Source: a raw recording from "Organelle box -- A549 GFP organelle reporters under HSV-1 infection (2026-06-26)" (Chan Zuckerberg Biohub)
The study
Live A549 human lung adenocarcinoma cells, each well carrying one GFP-tagged organelle marker, are left uninfected or given mCherry-tagged herpes simplex virus 1 (HSV-1) at MOI 3 and imaged on a spinning-disk confocal.

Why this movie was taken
It is one of many fields in a collection pairing organelle reporters with infection; nobody chose it for what it shows, and it may be uneventful. This field received virus. Top left: GFP-tagged G3BP1, a marker for stress granules (maximum projection, which may not span the cells' whole depth). Top right: label-free phase, one plane. Bottom left: the virus's mCherry, which fills infected cells, one plane. Bottom right: Hoechst (DNA), one plane. There are 7 frames, at 0, 3, 6, 9, 12, 15 and 18 h after virus was added; 0.352 µm per pixel. Cells can move, divide or detach unseen between frames. Fluorescence is shown with gamma 0.7 and fixed contrast, and the brightest parts can saturate. Bleaching, drift and focus are not corrected. Uninfected fields (well A5) share the layout; fields of one well may overlap.

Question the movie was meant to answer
Do G3BP1 distribution, cell shape, viral mCherry and nuclear DNA staining change over 18 h after virus is added, and if so when and in which cells?

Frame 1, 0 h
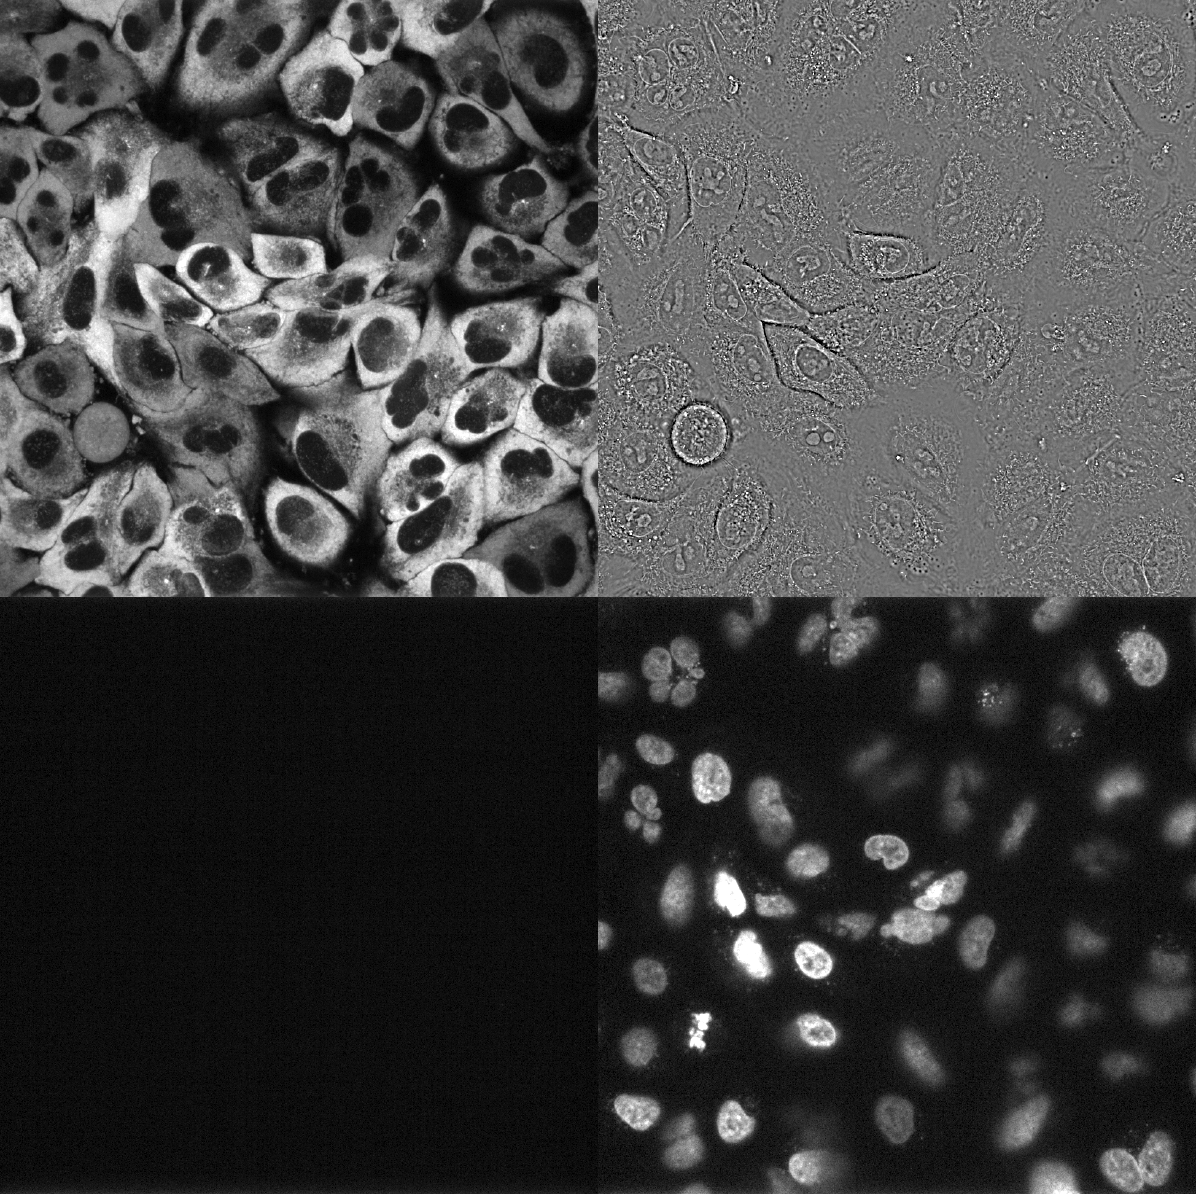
These A549 lung carcinoma cells form a nearly continuous epithelial-like sheet, and at 0 h it looks unstressed and shows no sign of infection. G3BP1 is an RNA-binding protein that normally stays dispersed in the cytoplasm. When translation initiation stalls and untranslated mRNA accumulates, it condenses with that mRNA into stress granules. Here it fills the cytoplasm diffusely and is excluded from nuclei, with only a few small bright puncta in some cells, too sparse to call a stress response. Its level varies between neighbours, probably from uneven reporter expression.

Many nuclei are lobed or split into several bodies, seen both as G3BP1-free areas and with Hoechst, so irregular nuclei predate any viral effect. One rounded cell is in mitosis: its chromosomes are condensed, and G3BP1 spreads through the whole cell because no nuclear envelope excludes it. Hoechst blur in other cells reflects the single focal plane.

Viral mCherry is absent, as expected before viral genes are expressed. In other work, HSV-1 replicates its DNA in nuclear compartments, displaces host chromatin and rounds cells up, while countering the PKR signalling that would trigger stress granules. The experiment asks whether G3BP1 condenses or stays dispersed as infection proceeds.

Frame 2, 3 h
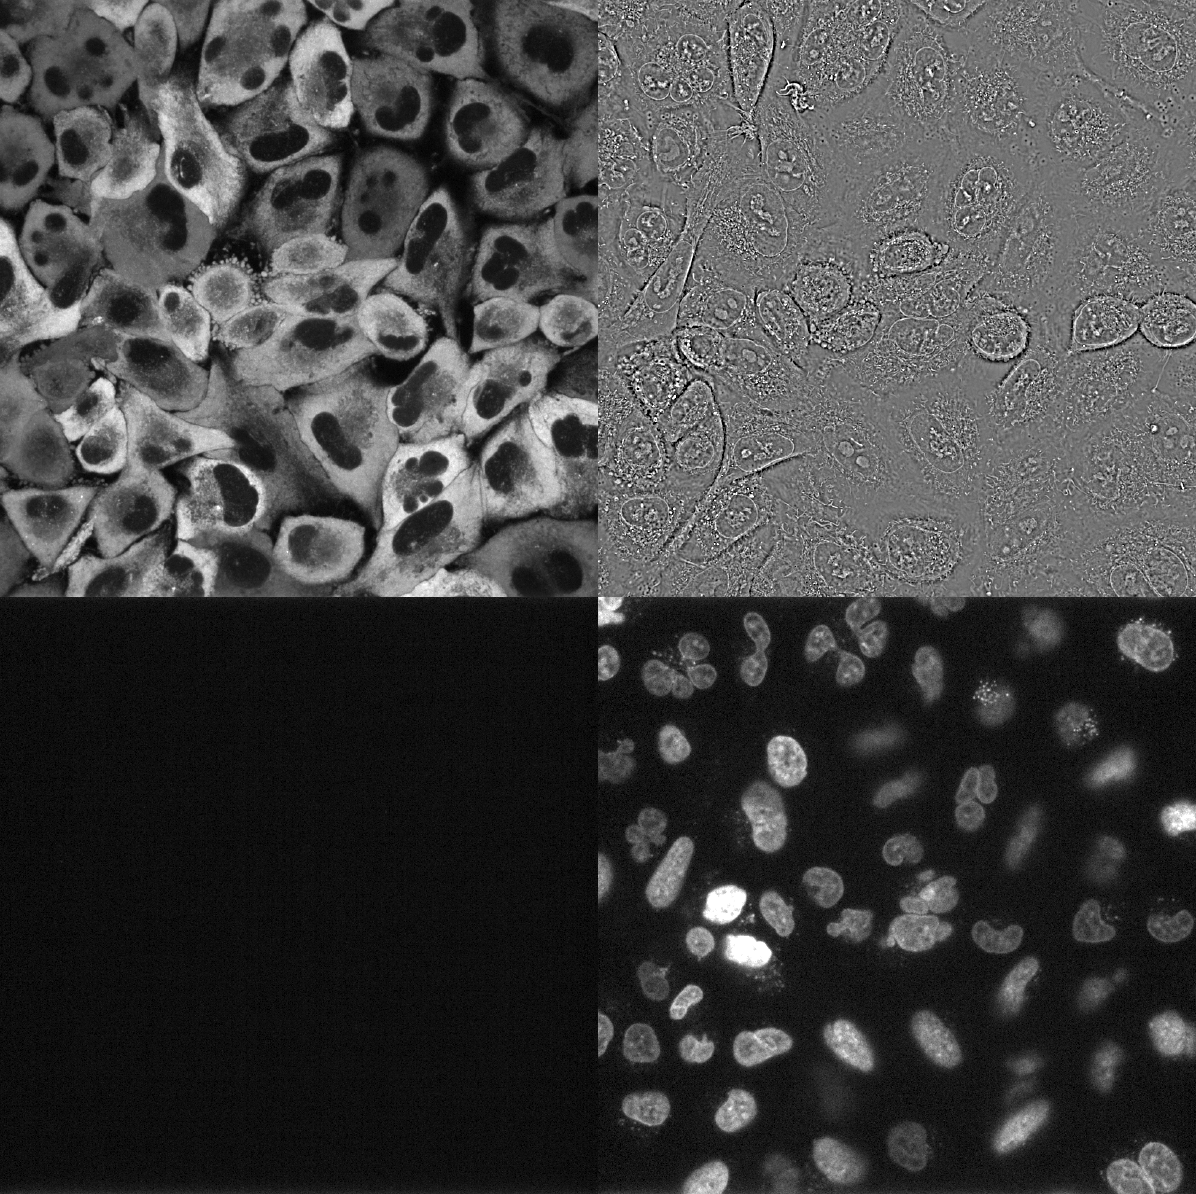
The cells have not mounted a stress-granule response by 3 h. G3BP1 stays diffuse in the cytoplasm and out of the nuclei, with the same few scattered puncta as before, so widespread translational arrest is unlikely. Viral mCherry is still absent, which cannot rule out viral entry because the reporter must be expressed and mature first.

Several cells have begun to retract. In the middle of the sheet and near one edge, cells that were flat at 0 h have rounded up, gaining sharp phase outlines, although the sheet still covers over 90% of the field. Around some, G3BP1-containing cytoplasm forms a fringe of small beads, probably blebs or remnants on retraction fibres. Their Hoechst nuclei are uncondensed, and some are crescent-shaped and pushed aside, so this is not mitotic rounding. Cells in two uninfected fields stay flat and spread over this interval, so time on the microscope alone does not explain it; early HSV-1 disruption of the cytoskeleton and adhesion is more likely, though a reaction to the inoculum itself is not excluded.

The mitotic cell is gone; two small neighbouring cells with re-formed nuclei at its former position are probably its daughters.

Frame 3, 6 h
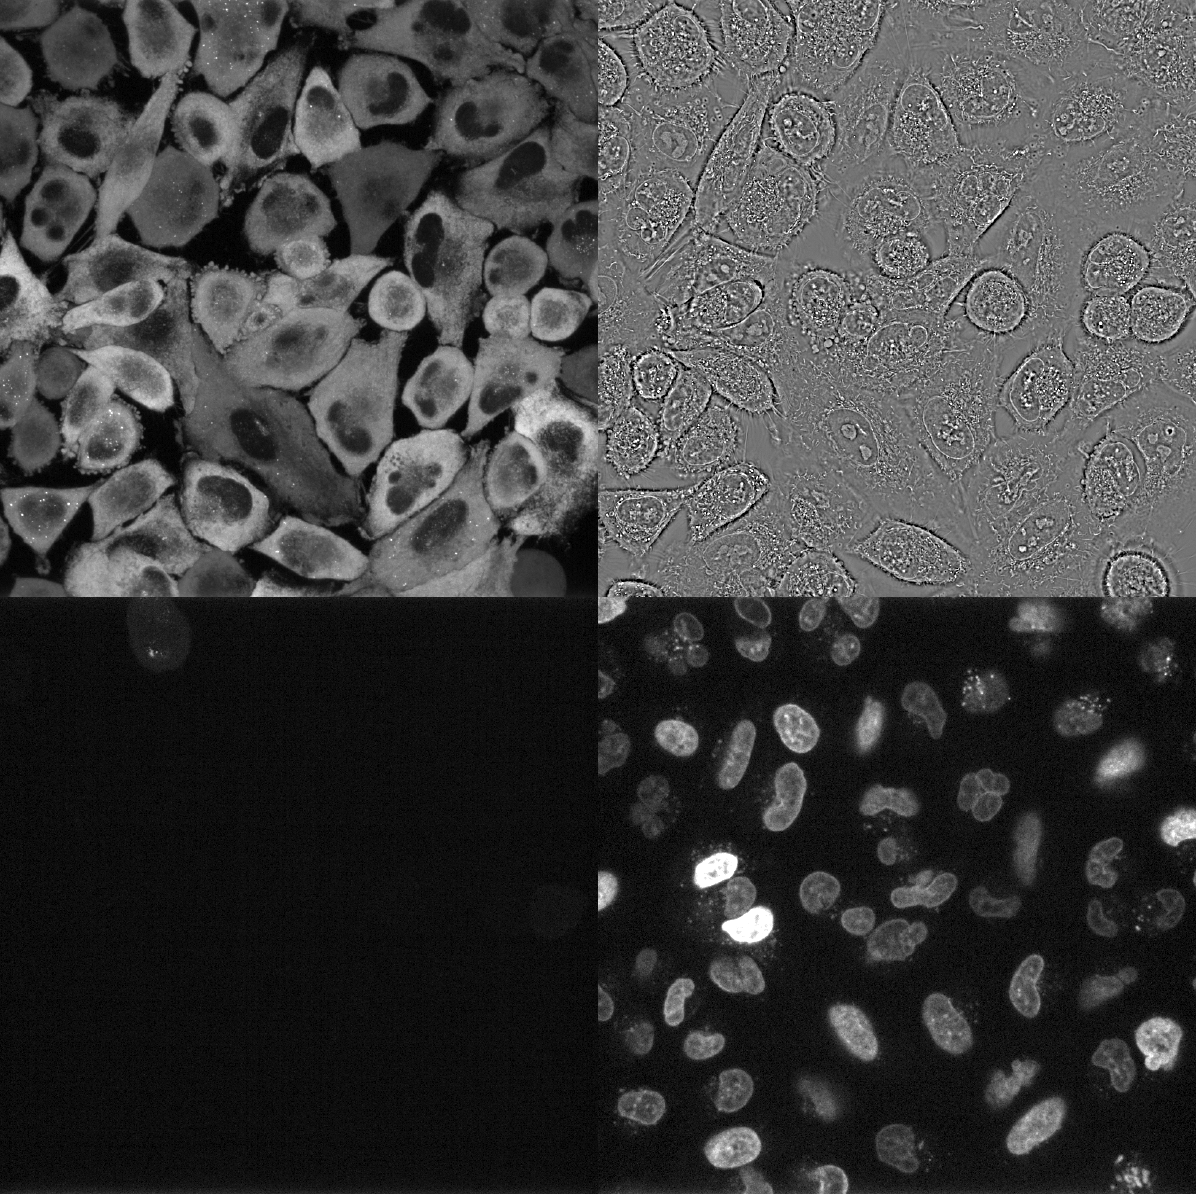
By 6 h the sheet is coming apart. Many cells have shortened, thickened or rounded, opening gaps between neighbours and leaving beaded, G3BP1-filled fringes at their edges. Viral gene expression is now just detectable: mCherry faintly fills one cell near the top, with a few brighter specks, and barely appears in a rounded cell in the cluster at the right. That first expresser already has one nuclear body whose Hoechst is a rim around a dark interior, the earliest sign that viral replication may be displacing chromatin. Retraction reaches far more cells than visible mCherry. At MOI 3 most cells should receive virus, so early cytoskeletal and adhesion changes probably precede detectable reporter; uninfected fields are still spreading at 6 h, which argues against culture stress alone.

Small G3BP1 puncta have become more noticeable in a minority of cells, including a large multinucleate cell beside the first expresser; nearly all of them lack mCherry, while most G3BP1 stays diffuse. They may be small stress granules, but there is no broad condensation. Nuclear exclusion looks weaker in rounded cells, probably because the projection adds cytoplasm above the nucleus.

One round cell at the lower right, binucleate at 3 h, now has clumped chromatin and no G3BP1-free nucleus, so it has probably entered mitosis.

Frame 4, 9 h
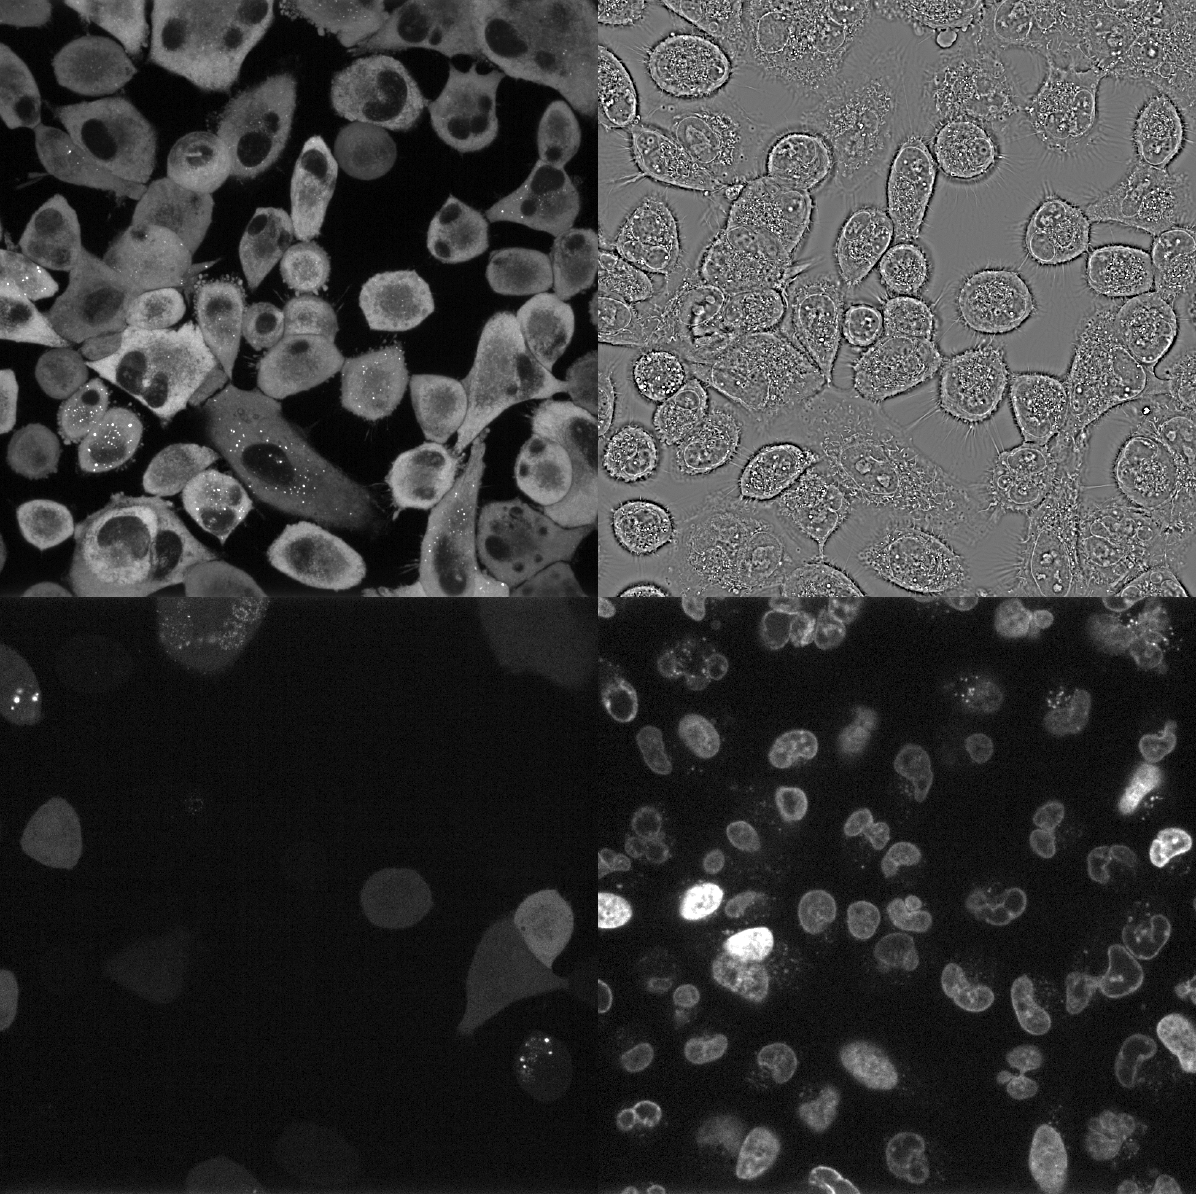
Infection has entered a productive phase, and the stress response is separating by cell. About thirteen cells now show mCherry, with bright specks in a few, so viral expression has spread but is unsynchronised. In several of these cells Hoechst has become a rim around a dim interior, which fits viral replication compartments displacing host chromatin, as seen in other cell types (PMC6832731). About four nuclei in ten are now dimmer inside than at the edge, against under one in ten in uninfected fields.

G3BP1 has condensed clearly in a minority: a broad flat cell below the middle of the sheet, which had only a few specks at 6 h, now has about thirty granules around its nucleus. Granule-bearing cells lack obvious mCherry, while mCherry-positive cells keep G3BP1 mostly diffuse. Viral blocking of PKR signalling could explain this split, but the granular cells may be early-infected, abortively infected or bystanders.

The large cell at the top was already multinucleate at 0 h. It has now turned mCherry-positive, lost its 6 h puncta and gained nuclear bodies, while the separate expresser beside it is gone, so the two have probably fused.

Retraction has opened wide gaps, the sheet covering about 70% of the field. The cell with clumped chromatin has flattened again as one cell with many small nuclei, so its mitosis probably failed to divide it.

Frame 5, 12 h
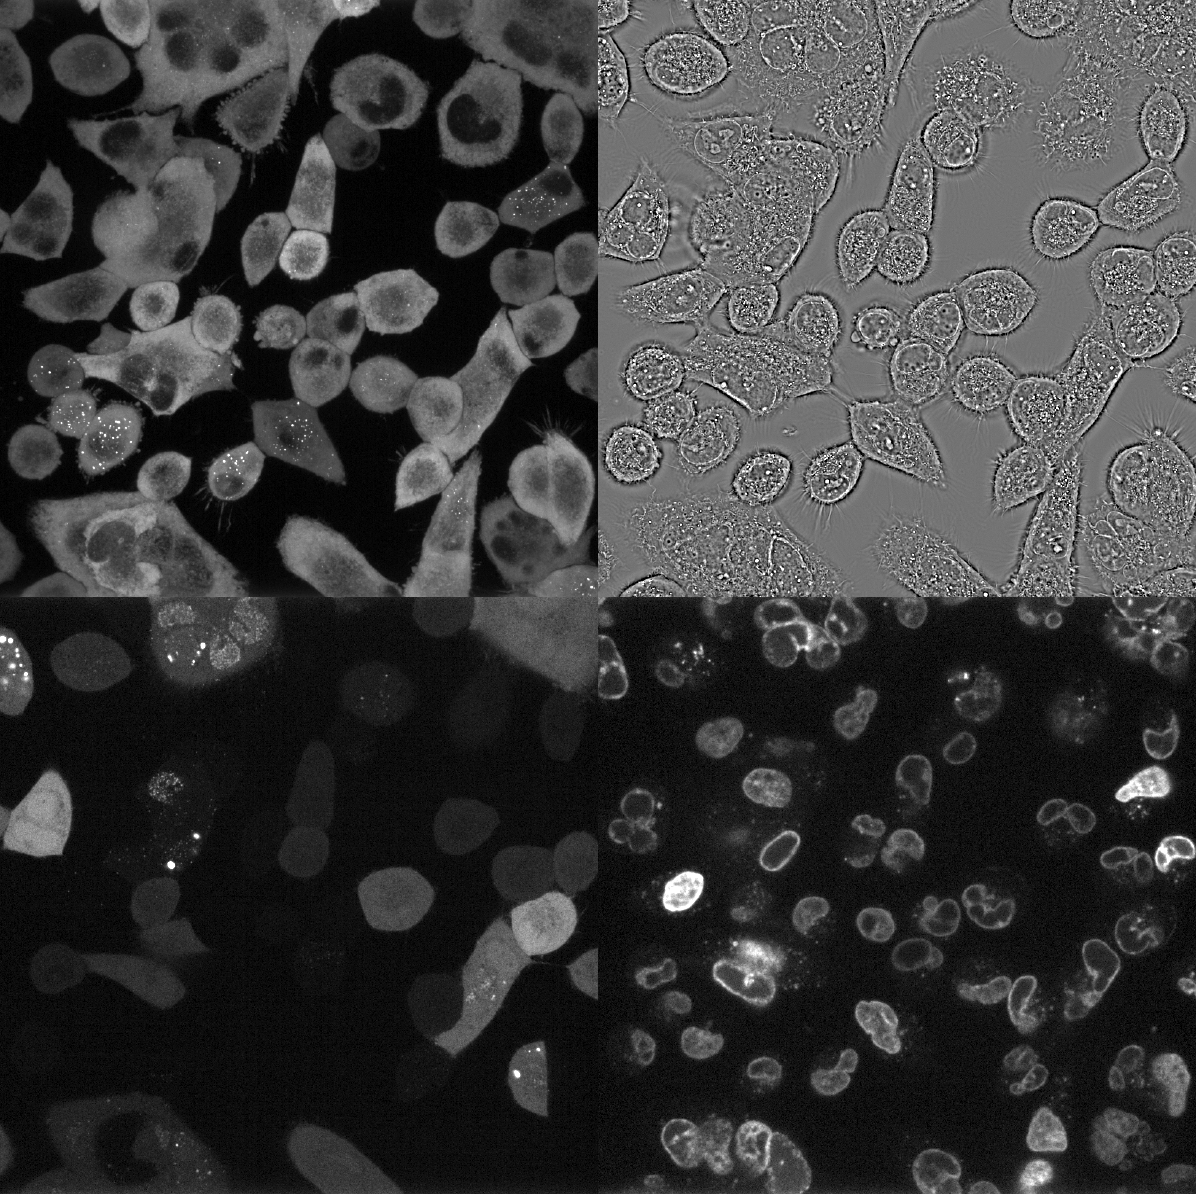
Infection is now spreading through the population while viral output rises in the cells that started first. More than twice as many cells show mCherry, many of them faint newcomers, and several 9 h positives are much brighter. In the multinucleate cell at the top and one cell to its lower left, mCherry specks now crowd within Hoechst-bounded nuclei, which could be viral protein or assembly sites. More Hoechst nuclei are hollow rims, as expected if replication compartments keep pushing chromatin outward.

Granules persist in much the same minority. The broad granular cell has contracted to a compact diamond, its granules still near the nucleus, and a rounded granular cell at the left has kept its granules since 6 h; neither shows mCherry. A nearby rounded cell has gained granules as its mCherry, barely detectable at 9 h, has risen, so the earlier split is not absolute; bright mCherry cells still have mostly diffuse G3BP1.

G3BP1 exclusion from nuclei has weakened across the field, even in some spread cells, whereas uninfected cells keep nuclei dark. Thickened cytoplasm over the nucleus explains part of it; leakier envelopes are possible but untested, and some spread cells still have sharply dark nuclei. A small mid-sheet cell now blebs, but its nucleus is not condensed and mCherry is just appearing, so death is not indicated.

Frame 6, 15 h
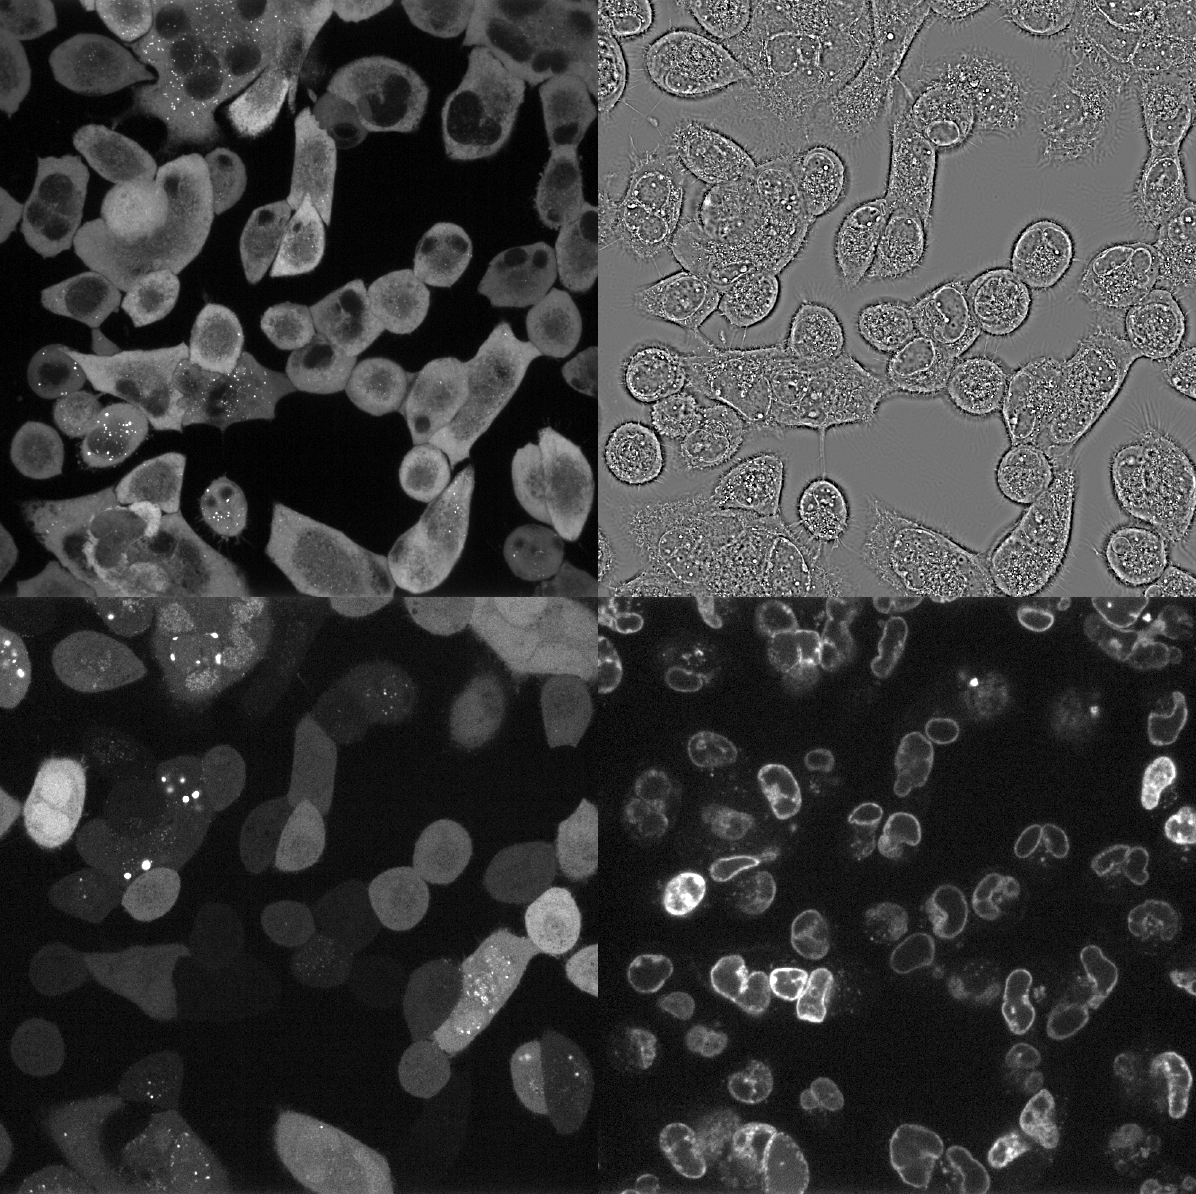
By 15 h most cells carry at least faint viral mCherry; positive cells make up about three-quarters of the cell area. Early expressers have brightened, and the elongated cell at the right is more widely strewn with specks, probably viral protein accumulations. Hollow Hoechst rims are now the majority form, consistent with continuing replication and chromatin displacement.

G3BP1 condensation is dynamic rather than a one-way switch. Dozens of fine puncta now dot the mCherry-positive multinucleate cell at the top, which had almost none at 9 h, further weakening the earlier split. Its G3BP1 thus condensed before viral expression, dispersed as mCherry came on and is condensing again, although an overlapping cell could contribute. In other work HSV-1 replication can itself induce stress granules later in infection, through STING and PERK rather than PKR (PMC13431489). The diamond-shaped cell has probably moved and respread against its flat neighbour, keeping smaller, more scattered granules as faint mCherry appears. A granular cell near the right edge has lost its puncta without detectable mCherry, so granules can dissolve before the reporter is seen, whereas the rounded granular cell at the left keeps its own and stays mCherry-negative. The brightest mCherry cells still keep G3BP1 mostly diffuse.

Nuclear exclusion of G3BP1 remains weak overall but is sharp in paired nuclear lobes of several right-hand cells, so not every infected cell has lost it.

